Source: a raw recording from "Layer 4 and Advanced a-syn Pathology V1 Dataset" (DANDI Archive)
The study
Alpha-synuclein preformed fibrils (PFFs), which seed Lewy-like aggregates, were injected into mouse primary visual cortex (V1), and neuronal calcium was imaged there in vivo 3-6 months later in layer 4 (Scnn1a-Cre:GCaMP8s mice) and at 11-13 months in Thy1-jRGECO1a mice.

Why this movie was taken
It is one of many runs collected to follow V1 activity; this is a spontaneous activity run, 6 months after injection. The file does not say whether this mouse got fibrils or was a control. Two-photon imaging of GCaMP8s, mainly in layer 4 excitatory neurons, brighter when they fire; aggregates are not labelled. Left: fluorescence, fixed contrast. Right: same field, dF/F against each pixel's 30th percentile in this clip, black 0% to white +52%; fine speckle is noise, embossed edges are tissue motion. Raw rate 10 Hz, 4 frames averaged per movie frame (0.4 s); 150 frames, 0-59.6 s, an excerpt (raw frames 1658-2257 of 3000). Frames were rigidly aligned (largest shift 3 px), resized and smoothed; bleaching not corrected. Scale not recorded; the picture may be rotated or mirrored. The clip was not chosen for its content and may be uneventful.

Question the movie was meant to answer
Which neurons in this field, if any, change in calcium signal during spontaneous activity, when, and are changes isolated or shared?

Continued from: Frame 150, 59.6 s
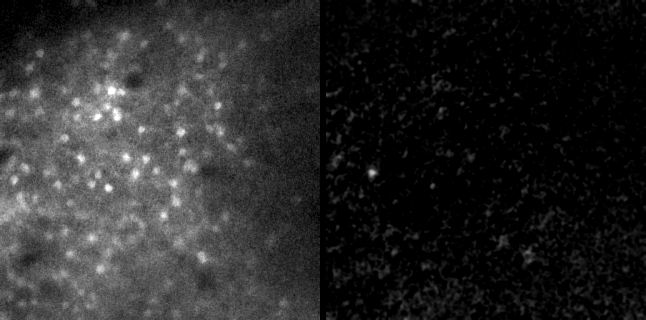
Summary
This patch of mouse V1 contains mainly layer 4 excitatory neurons, driven by thalamic and recurrent input and restrained by local inhibition. Spiking admits calcium, which GCaMP8s reports until the cell clears it. Most resolved somata stayed near baseline while a few fired. An edge neuron was decaying at 0.0-1.2 s; a different cell at the sparse margin fired at about 10.8-16 s. A border cell was active at 2.0-7 s. At 15.2-15.6 s several cells started nearly together; among them a central neuron fired repeatedly, peaked at 30.0 s and was nearly silent by 35.2 s. A dim-resting neuron on the densely labelled side fired at 43.2-44.4 s, at 52.8 s and repeatedly from 54.8 s, peaking at 58.8 s. Tissue-wide rises of 10-25% recurred throughout, usually lasting about one 0.4 s step. Somata mostly stayed sharp during them, so brief neuropil volleys are likelier than focus shifts. Clear displacement occurred at 0-1.6, 42.0-44.0, 48.0-48.4 and 52.8-53.2 s.

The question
The movie answers this partly. A small minority of neurons clearly change, many with their own time courses: the edge cell (0.0 s), the border cell (4.4 s), the central cell (15.2-35.2 s), the far-edge cell (33.6 s) and the dim-resting cell (43.6 and 54.8-59.6 s). They are not purely isolated. Distant cells started together at 10.8 s and 15.2 s, cells overlapped at 29.6-30.0 s, and a short volley reached several sites at 44.4 s. Somatic onsets fell on raised tissue signal more often than chance predicts (mean 7% against 3%, even away from displaced periods), which suggests partly shared drive; simultaneous onsets alone did not clearly exceed chance. The one-step collapses at 12.4, 20.0 and 39.6 s do not argue for movement, because jGCaMP8s halves in about 0.14 s in V1 (PMC10060165). Small tissue shifts accompany some pulses, so a movement component remains possible. Treatment is unknown, so nothing here bears on fibril effects.

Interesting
First, several strong transients came from somata that are dim at rest, while many bright somata barely changed. Bright cells may have high resting calcium or expression, or be less responsive. I am moderately sure of the pattern, less of its cause, since low baselines inflate dF/F. Baseline- and neuropil-corrected event rates across the full run, with a calcium-independent co-label, would test it.

Second, a few cells kept calcium raised for many seconds, the central neuron with interruptions for about 20 s. This could mean repeated bursting, persistent local drive or slowed clearance. Bursting seems likeliest, with moderate confidence. Spike inference at the full 10 Hz, or targeted recording of these cells, would separate these.

Third, the tissue-wide pulses scale with local baseline brightness almost everywhere, including sparsely labelled tissue, and recur every one to a few seconds. In layer 2/3 of V1, neuropil fluctuations are coherent over at least 200 micrometres and depend on brain state (PMC5519560), so synchronous neuropil activity is my first guess, with moderate confidence. Locomotion or arousal could drive both pulses and movement, notably at 42.0-44.0 s. Pupil and running records, plus a calcium-insensitive reference channel, would test it.

